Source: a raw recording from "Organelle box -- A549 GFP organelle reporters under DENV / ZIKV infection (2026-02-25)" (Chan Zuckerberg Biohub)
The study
Live A549 human lung adenocarcinoma cells, each well carrying one GFP-tagged organelle marker (EDC4, MAP1LC3B, NCLN, ATP1B3 or GOLGA2), were imaged in 3D every 6 h on a spinning-disk confocal, in two uninfected wells, a Dengue-virus well and a Zika-virus well.

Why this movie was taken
It is one of 9 fields from the Zika well (D5) with the GOLGA2 marker, part of a collection for comparing organelles with and without virus; it was not picked for what it shows. Left: GFP-GOLGA2 (Golgi apparatus), the archive's maximum projection, which may not span the whole cell depth; gamma 0.7, fixed contrast, brightest parts may saturate. Right: label-free phase reconstructed from brightfield, one plane. 0.352 µm per pixel. Four frames, at 0, 6, 12 and 18 h after the first; filming began a few hours after virus was added, dose not given. No channel shows which cells are infected, and only a minority of cells on the plate appear to carry the tag. Cells can move, divide or detach unseen between frames. Bleaching, drift and focus are uncorrected; fields may overlap.

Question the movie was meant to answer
In a Zika-exposed well, do the GOLGA2 signal and the cells' appearance in phase change over 18 h, and if so, how?

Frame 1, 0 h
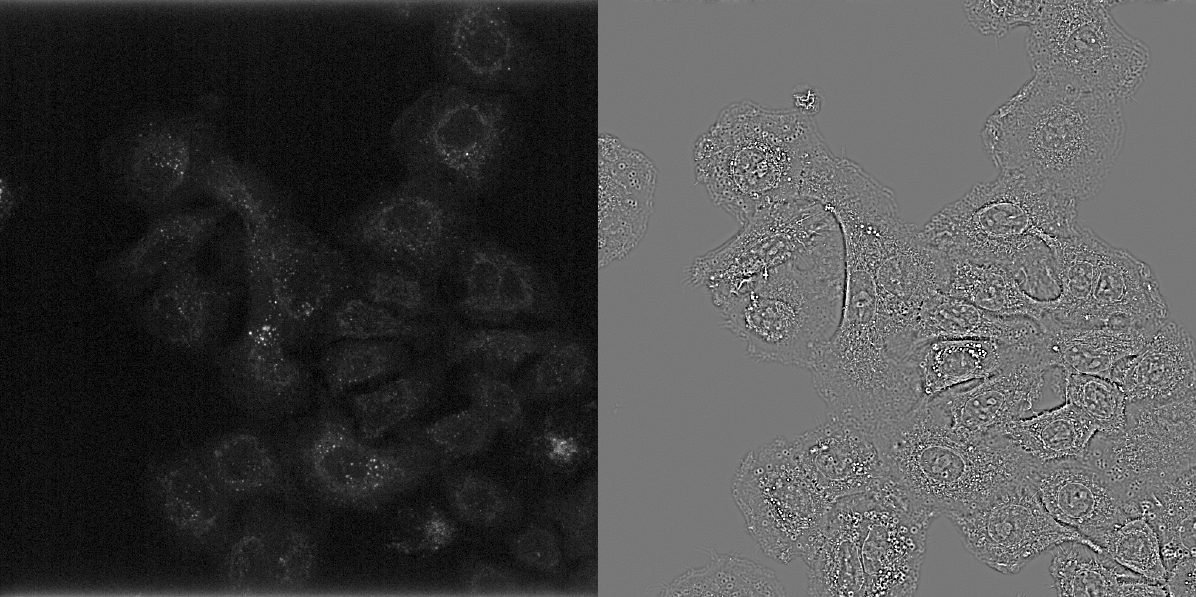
These A549 cells are lung epithelial cells growing as a cohesive island. Each should keep a Golgi apparatus beside its nucleus, where proteins arriving from the ER are processed and sorted. GOLGA2 (GM130) is a cis-Golgi matrix protein that helps tether incoming vesicles and link stacks into a ribbon, normally gathered near the centrosome by microtubules and dynein. Zika virus, in other work, replicates on remodelled ER, buds into the ER lumen and matures through the Golgi, where furin cleaves prM. The experiment therefore asks whether infection loosens, scatters or dims this organelle, and whether the cells themselves deteriorate.

A few hours after exposure, the population looks healthy: cells are spread and attached, with thin lamellae at the island's free edges, intact nuclei with nucleoli, and granular cytoplasm. Only two cells, toward the island's lower right, hold compact, bright GOLGA2-like clusters, probably tagged Golgi ribbons. Most others show faint cytoplasmic haze and perinuclear specks, which may be largely autofluorescence, for example from lysosomes. A few cells have brighter scattered puncta that could be Golgi fragments or autofluorescent vesicles. Nothing here identifies infected cells, and those puncta cannot be attributed to Zika; this frame is the baseline.

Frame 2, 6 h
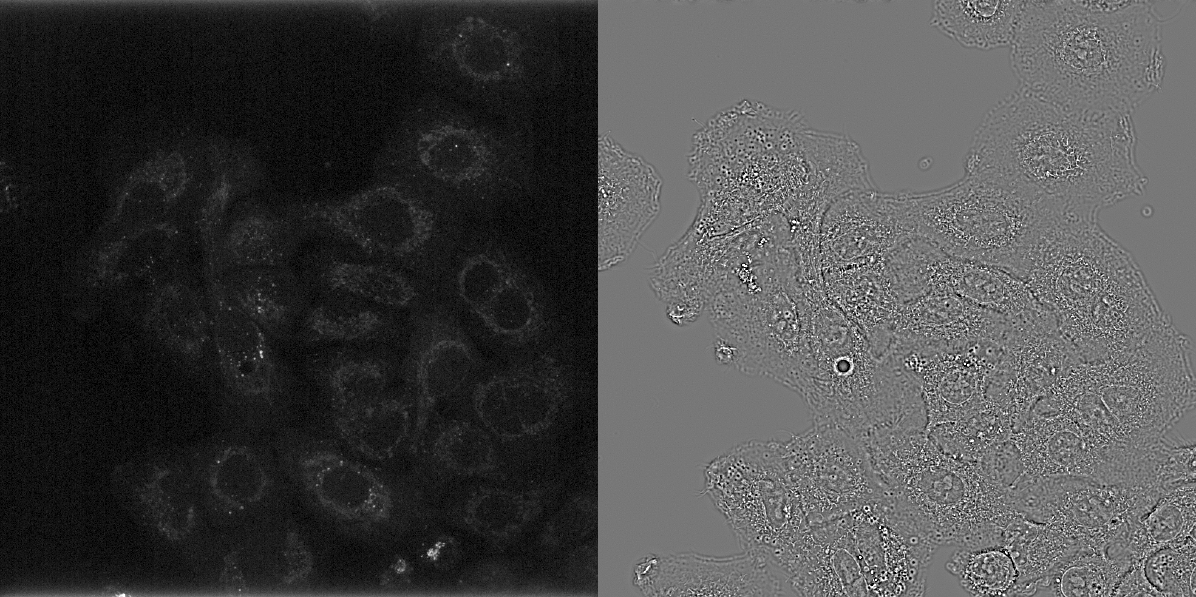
The epithelial island stays alive and active: its cells spread and rearrange, closing most of the gaps and sharp-edged borders seen between them at 0 h, while its outer cells keep broad lamellae. Crawling and renewed cell-cell contact could account for this, and there is no widespread rounding or loss.

The compact GOLGA2 signal changes in too few cells to show a trend. The right-hand cluster is no longer where it was, so its cell may have moved away, detached or divided. Near the lower one, two small, brighter bodies now lie about 15 µm apart in two adjacent cells, one compact and one spread, each with its own nucleus. The lower cell may have divided and shared its Golgi between daughters, but one body could instead belong to a cell that moved in.

In the other cells, the faint haze now outlines the nuclei more crisply, probably partly because of a different focal depth. The lower central cell with scattered puncta keeps them beside its nucleus, though they look dimmer. In a second punctate cell, near the island's left side, a sharply rimmed, round body about 5 µm across has appeared beside the nucleus; it excludes the haze and has puncta around it, so it is probably a vacuole. At least two cells on the right hold paired nuclei inside one shared haze. None of this indicates Golgi fragmentation by Zika.

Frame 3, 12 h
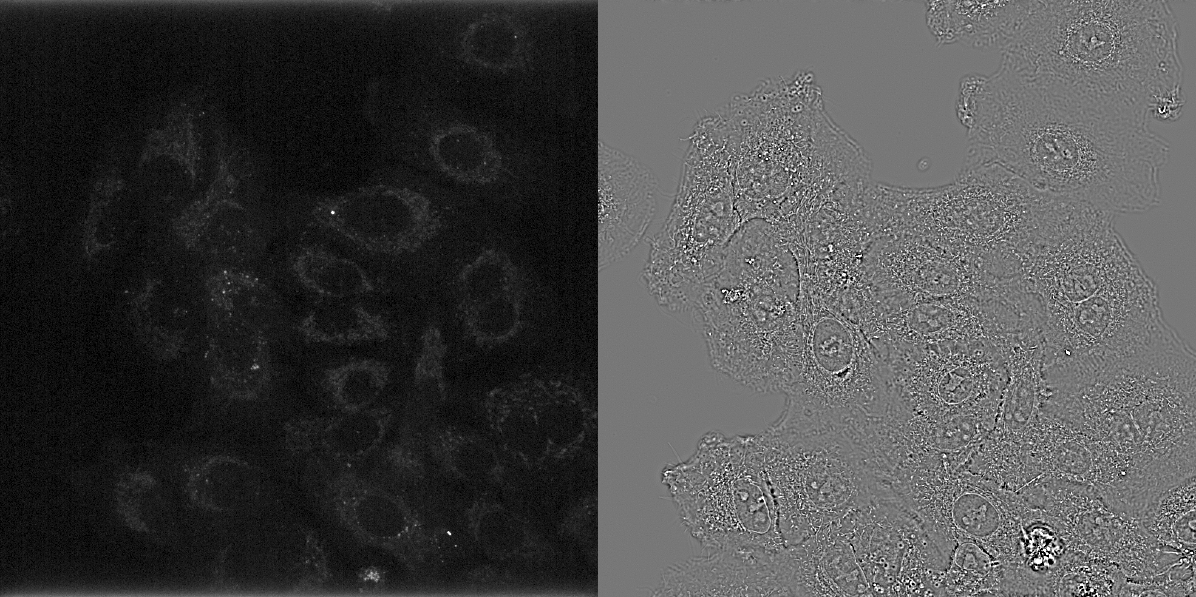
Most of the epithelial sheet remains attached and keeps remodelling: the outer cells still spread lamellae, their nuclei and nucleoli look intact, and two cells with paired nuclei persist on the right. Sharp borders reappear between several cells, but granular cytoplasm still fills the spaces that were open at 0 h, so the sheet has not come apart again. Two upper cells have rough, bunched edges, probably ruffling or local retraction.

One rounded, coarsely textured cell or remnant, about 14 µm across, now sits near where the brighter GOLGA2 body lay at 6 h. It looks more like a dying cell than a smooth mitotic one, and only tiny bright spots overlap it. A second coarse patch is cut by the island's lower edge. The other bright cluster lies against the intact nucleus of an attached cell, as a compact Golgi should; it is probably one of the two clusters from 6 h, though a six-hour gap leaves this unproven.

In the left-hand punctate cell, the round vacuole-like body is gone, and a small dark crescent with one bright spot beside it lies at that pole of the nucleus, perhaps its shrunken remnant. The cluster of puncta above belongs to a neighbouring cell with its own nucleus. Elsewhere the perinuclear haze is slightly dimmer, as bleaching or focus could explain. One dying cell and a few puncta do not establish a Zika effect.

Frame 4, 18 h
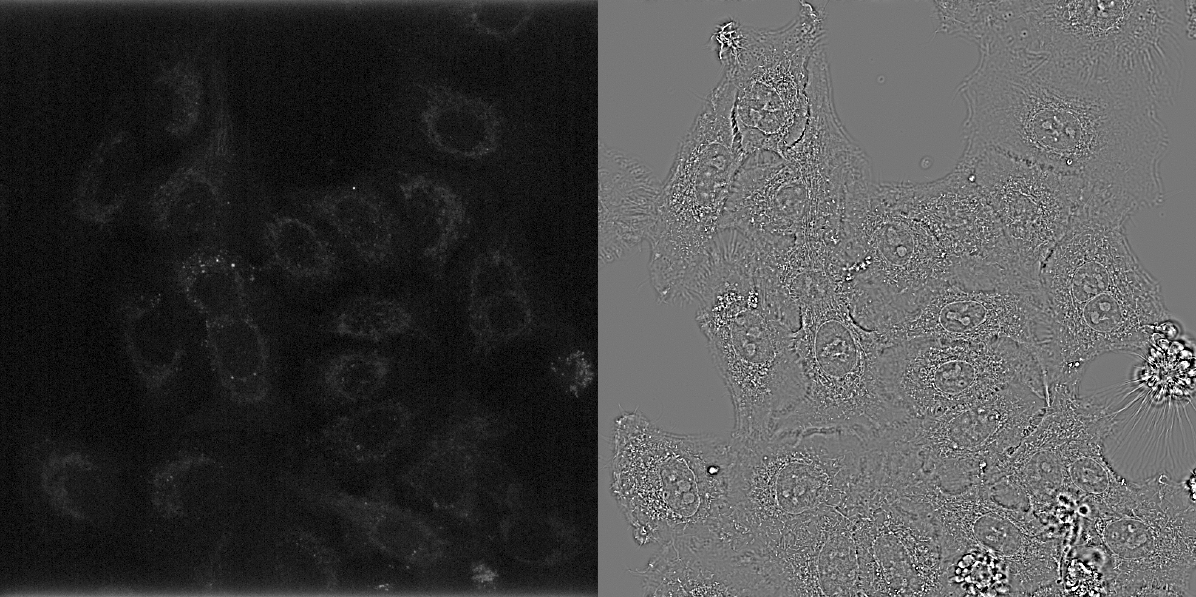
Cell death is now more evident: at least four rounded, coarsely blebbed bodies lie along the island's lower and right sides, one of them cut by the field edge, and a strand of beaded fragments joins them. The clearest is anchored by thin radiating retraction fibres beside a newly opened gap. The broad, flat cell with two adjoining nuclei and speckled haze that occupied this region is gone, so it probably rounded up and collapsed here. Blebbing suggests apoptosis, but without a death marker this is uncertain. Speckled signal over the right-hand and lower-right bodies could be broken-up Golgi or condensed autofluorescence.

The compact cluster that sat beside an intact nucleus at 12 h is no longer there; a blebbed body with only a few bright specks lies within about 6 µm of that place, so its cell has probably died rather than losing its Golgi while healthy. Most other cells remain spread with intact nuclei, including the remaining paired-nuclei cell. Their haze is slightly dimmer, as bleaching could explain. Puncta persist mostly around the upper of the two neighbouring nuclei on the left, and the lower one keeps only a few.

Zika could cause late death, but so could culture stress or imaging. With no compact GOLGA2 ribbon left in a healthy-looking cell to follow, Golgi disruption remains unproven.

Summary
A549 cells form an adherent epithelial sheet. GOLGA2 supports vesicle tethering and ribbon linking at the cis-Golgi; Zika virions, in other work, assemble at the ER and mature through this organelle. At 0 h most cells are spread and look intact, and only two hold compact, bright GOLGA2-like clusters. By 6 h the cells have closed most gaps between them. The right-hand cluster is gone from its place, and two small bright bodies lie near the other, in two adjacent cells, perhaps daughters of a division. At 12 h remodelling continues, some sharp borders return and one coarse, rounded, probably dying cell appears; one compact cluster remains beside an intact nucleus. By 18 h at least four blebbed bodies lie along the island's lower and right sides, some with speckled signal, and a broad two-nucleus cell beside a new gap has probably collapsed. Most other cells still spread lamellae around intact nuclei. Their perinuclear haze, possibly largely autofluorescence, looks crisper from 6 h, and its brighter parts dim by about a third over 18 h. Three uninfected fields show the same crispening and dimming, which fits focus and bleaching.

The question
The movie answers this partly. Cell appearance changes: no clearly dying cell stands out within the sheet at 0 or 6 h, one appears at 12 h and at least four at 18 h, while most of the sheet survives. In comparison fields, two others from this well also contain blebbed cells, and three from two uninfected wells show none clearly, only smooth rounded cells that look mitotic. That hints at more death in the Zika well, but fields of one well are not independent and infection is unmarked. In other work Zika's effect on A549 varies: one low-dose study saw no cell loss over six days in wild-type cells [PMC7349056], whereas strain MR766 at higher dose collapsed the layer's impedance by about three days [PMC9431523].
The bright GOLGA2 signal also changes, from two compact clusters at 0 h to none in a healthy-looking cell at 18 h, where speckles lie over blebbed cells. Cell movement, division and death can explain this. Other cells in the same well keep compact ribbons at 18 h, so general Golgi breakup is not seen. Elsewhere GM130 became diffuse in Zika-infected Vero and BHK-21 cells at 48 h [PMC8648732], later than this movie probably reaches. The faint haze gives no reliable Golgi readout.

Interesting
1. A round body about 5 µm across, beside a nucleus, excludes the haze at 6 h and is gone by 12 h, leaving a small crescent. It could be a macropinosome, a swollen endosome or engulfed material. Zika can cause extensive ER-derived vacuoles in other work [PMC6971992], but similar round bodies appear in an uninfected field, so one is no sign of infection. Confidence is high that it is transient, low on identity. Minute-scale imaging with dextran, a late-endosome marker and viral-antigen staining would test this.

2. Two cells appear to keep adjoining nuclei within a shared haze, one throughout and one until it is lost by 18 h, suggesting failed cytokinesis or cell fusion. Confidence is moderate, because two tightly apposed cells could look alike. An uninfected field has a three-nucleus cell, so this is probably a trait of the line. In another field of this well a large two-nucleus cell also gave way to blebbed remains by 18 h. Whether such cells die more readily is a guess; counting deaths by nuclear number would test it.

3. The dying cells lie in one part of the island. Local viral spread, local stress or chance could explain this, and confidence in true clustering is low with so few bodies. Spatial statistics across infected and uninfected fields, with a caspase reporter and viral-antigen staining, would test it.

